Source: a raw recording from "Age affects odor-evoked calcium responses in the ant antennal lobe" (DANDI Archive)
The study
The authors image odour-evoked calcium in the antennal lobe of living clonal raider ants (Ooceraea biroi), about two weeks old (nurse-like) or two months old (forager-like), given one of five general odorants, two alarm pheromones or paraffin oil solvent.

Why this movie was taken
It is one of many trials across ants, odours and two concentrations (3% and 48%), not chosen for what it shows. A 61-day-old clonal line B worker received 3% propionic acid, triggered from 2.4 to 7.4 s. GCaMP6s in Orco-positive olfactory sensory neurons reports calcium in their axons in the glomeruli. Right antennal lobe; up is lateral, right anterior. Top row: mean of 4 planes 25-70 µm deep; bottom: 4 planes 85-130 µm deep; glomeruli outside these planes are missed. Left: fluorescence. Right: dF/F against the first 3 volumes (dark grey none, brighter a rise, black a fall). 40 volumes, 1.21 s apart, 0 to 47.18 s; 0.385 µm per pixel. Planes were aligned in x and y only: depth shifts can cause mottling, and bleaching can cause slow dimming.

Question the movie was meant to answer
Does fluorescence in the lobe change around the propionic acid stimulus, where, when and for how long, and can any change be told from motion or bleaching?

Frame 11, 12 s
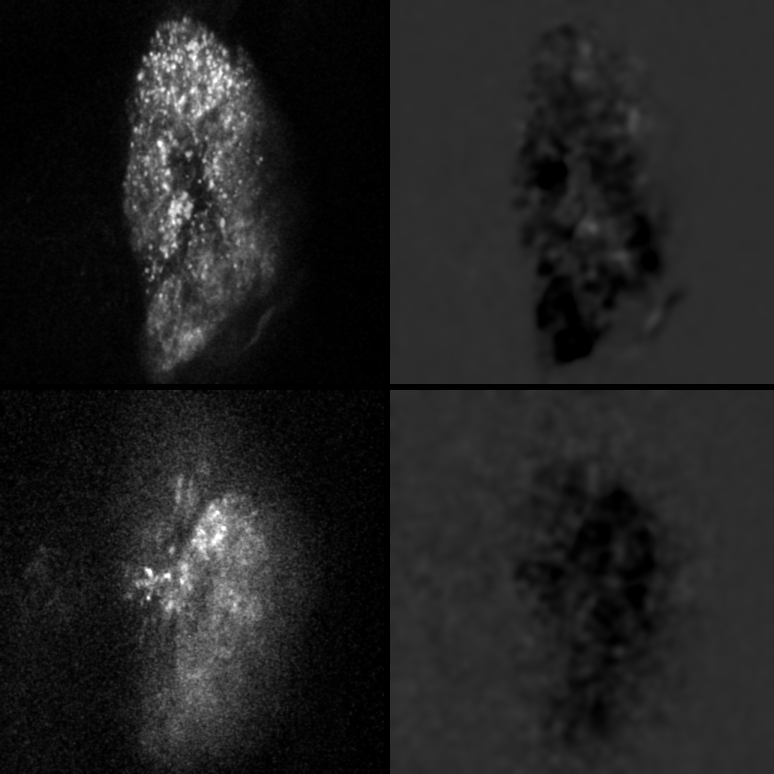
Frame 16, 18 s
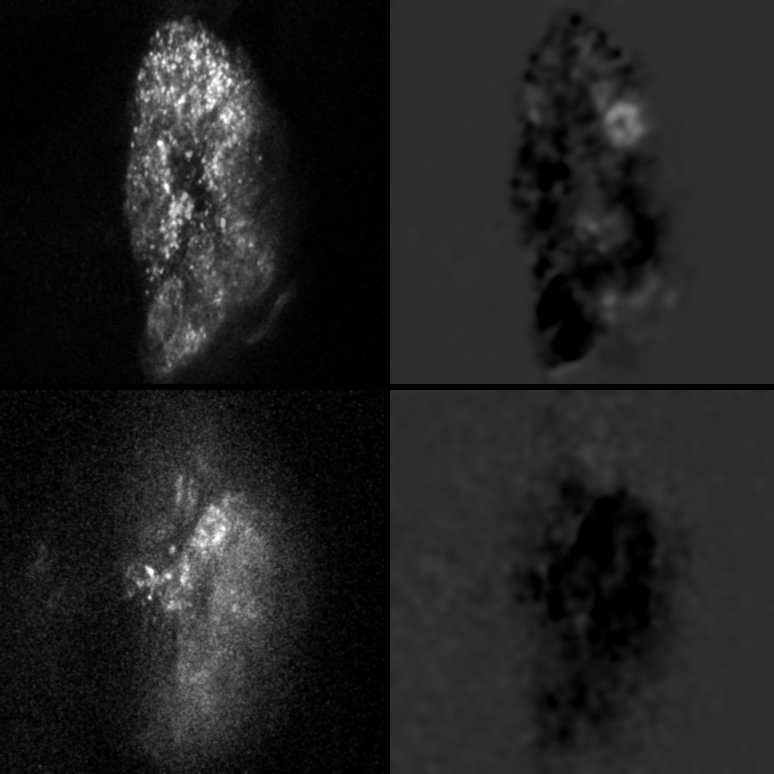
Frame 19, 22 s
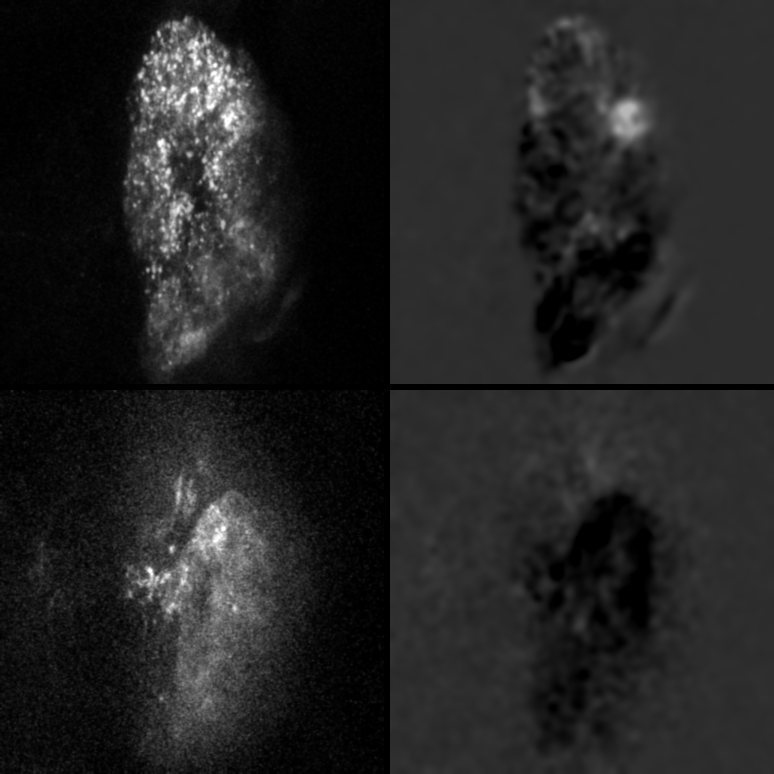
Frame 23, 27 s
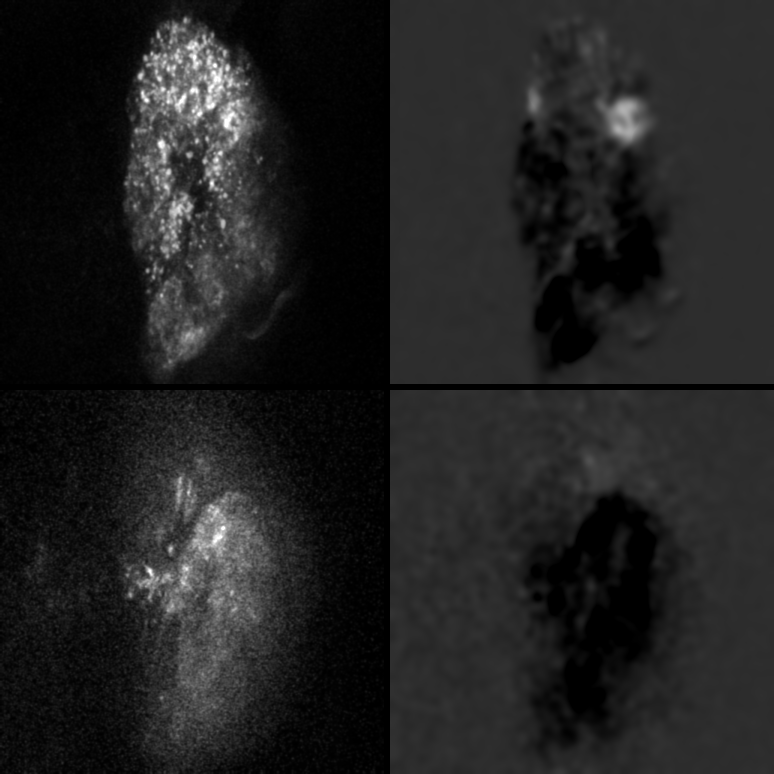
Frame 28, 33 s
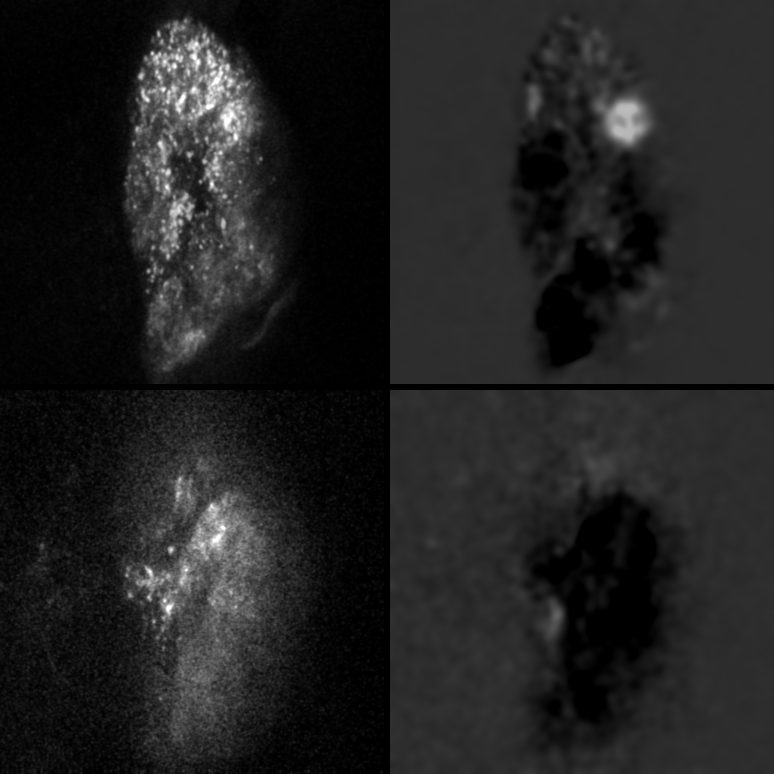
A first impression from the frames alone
One glomerulus-sized unit rises seconds after the odour and stays high to the end. Frames: a faint streak at 10-13 s (frames 9-12) becomes a ring by 15-18 s. It reaches about 54% above baseline at 22 s, about 75% at 41 s and still about 60% at 47 s, while adjacent tissue stays near baseline. The stimulus ended at 7.4 s. Established: bleaching cannot raise fluorescence, and GCaMP6s should fade within seconds once firing stops. Inference: Orco-positive axons of one receptor type may fire in a slow or post-odour mode for tens of seconds. According to the notes, the same unit rose late in a second propionic acid trial of this ant but not in its single 3-hexanone trial. Lingering vapour, a slow metabolite, a state change or odour-provoked depth drift remain possible.

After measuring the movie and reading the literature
An ant smell unit lights up late
In both of one ant's recordings with a five-second puff of propionic acid, but not in its one recording with a different odour, the same cluster of smell-nerve endings stayed quiet during the puff, brightened about ten seconds after it ended and was still bright when the recording stopped; a similar late cluster was clear in a second ant and doubtful in a third.

Each glomerulus of the ant antennal lobe collects the axons of one type of olfactory neuron. Decisive tests are missing: no solvent trial, single-plane data, vapour record or trial order was available.

In this recording a single glomerulus-sized unit on the anterolateral surface does nothing while propionic acid is given (2.4-7.4 s), then brightens and stays bright: 5-9% below baseline in frames 4-8, +20% at 15.7 s, +60% at 22 s, +75% at 41 s and +61% at 47 s, while tissue 10-14 µm away stays within 9%. Half the rise is reached at 17.0±0.3 s. It lies 8.6 SD above other discs. The first reader's description is right.

Could averaging four planes with uncorrected depth produce it? In part, possibly. The lobe drifts, the unit's trace correlates 0.83 with that drift and its inner texture changes (r=0.64), though the surround's does not (0.90). Against this, its loading is 9.6 SD from 270 other discs (largest 3.3), and the drift is half complete by about 10 s, before the unit rises. Late-falling patches are half the size and weaker. Bleaching lowers signal.

The same unit rises in 2 of 2 propionic acid trials of this ant (second half-rise 18.6±0.4 s) and 0 of 1 3-hexanone trials. A second ant has a discrete late unit elsewhere in the lobe, half-rise 18.4±0.4 s. A third ant, whose baseline had a depth jump, shows only irregular late patches under the stricter test. So a late riser is clear in 3 of 4 propionic acid and 0 of 2 3-hexanone trials: suggestive, too few to prove specificity. The unit also starts at different relative levels between trials and falls during 3-hexanone, which fits spontaneous change or carry-over.

Delivery and indicator work promptly otherwise: 3-hexanone lights a deep glomerulus by 4.8 s, fading by about 40 s, and propionic acid lights one deep spot at 6 s that stays on. That last trace warns that acid may linger; olfactometer measurements show propionic acid rising slowly and carboxylic acids tailing. A simple tail should not recruit a silent unit 10 s later, but vapour plus suppression at high dose could.

Nearest precedent, opened: fly receptor axons, where propionic acid causes negative responses in some glomeruli, sometimes followed by positive off responses. The ant rise is later and longer, without a clear dip. The source paper describes no delayed rise in the passages read, and its maps average frames 9-14; figures were unavailable.

I judge the calcium rise real (about 80%) and tied to propionic acid (about 60%). Sustained firing, cause and homology between ants are untested.

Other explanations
1) Lingering or slowly released acid vapour: about 40% as at least a contributor. For: carboxylic acids including propionic acid rise slowly and tail in olfactometers; a deep spot stays on from 6 s to the end. Against as sole cause: a tail should be strongest soon after the puff, while the unit is silent then; vapour plus suppression at high dose remains possible. 2) Rebound from inhibition: about 20%. For: small negative responses in G2 and G3 of young ants; fly negative-then-off responses. Against: no dip below the lobe in the main movie (0.01), only -0.05 in the repeat. 3) Depth drift: about 15%. For: lobe correlation falls; unit correlates 0.83 with the main drift component; its texture changes (0.64; 0.58 in the second ant); the lateral tip also brightens in places; similar-sized late fallers occur in some movies (2 in main, 2 in the repeat, with the first baseline). Against: the fallers are half the size (8-10 v 18-20 µm) and weaker (about -0.3 v 0.47-0.56), and none remains in the main movie with the second baseline; unit loading far outside other discs; drift precedes the rise; stable surround. 4) Spontaneous slow activity, state change or carry-over between trials: about 25%. For: the unit starts relatively brighter in the repeat and 3-hexanone trials (1.54-1.55 v 1.28) and falls in the latter; developing ant neurons are spontaneously active. Against: half-rise within about 1.6 s in three trials. 5) Bleaching or display scaling: excluded. 6) Indicator pH: under 5%. These overlap and need not sum to one.

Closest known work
Nearest: PMC5960692 (opened, passages; Drosophila): calcium in Orco-Gal4 receptor axons; on, off and prolonged classes; acetic and propanoic acid gave negative responses in some glomeruli, sometimes followed by positive off responses. Same: odour, cell compartment, rise after the stimulus. What is left as new: an ant, a delay of about 10 s after the end, at least 25-30 s of persistence and no clear dip; in the fly, positive responses in most glomeruli returned to baseline within a 20 s recording. PMC11265976 (opened; source paper): G4 response to propionic acid and slow 3-hexanone decay in PGb; no delayed rise described. PMC6208657 (opened, passages; cockroach): ON and OFF receptor neurons; OFF neurons fire as odour falls. PMC5579735 (opened, passages): propionic acid slow in olfactometers; supports the vapour rival. PMC13733831 (opened, abstract only): spontaneous activity in developing ant neurons. PMC2841603 (not opened): Camponotus odour maps. Fly 'supersustained' responses and the 2023 ant core-glomerulus paper were searched for and not found.

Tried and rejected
A fixed 4 SD threshold gave 16.9 s in all three measured trials, but its noise window included frames 9-12; half-rise times were used instead. A piecewise-linear onset fit gave 6.0 s with a 25 s ramp for the main unit: driven by the small step at 9.7 s; that run also crashed before finishing. rec_16038355: frames 2-3 are displaced, so it first looked positive everywhere. After re-baselining to frames 4-8 it showed five late patches, but with lobe-wide normalisation and a size limit only two irregular superficial ones (solidity 0.64, 0.85) plus one in the deep panel survived, and the posterior unit dropped out; it is now counted as equivocal. The 3-hexanone trial of the same ant has one small 8 µm superficial riser with the first baseline, but it was already up in frames 4-8 and is gone with the other baseline. Deep late risers were seen in the repeat trial (217,191) and were not pursued. Regression on drift components with three components fits any slow trace (R2 0.94 in the second ant), so only loadings and timing were used.

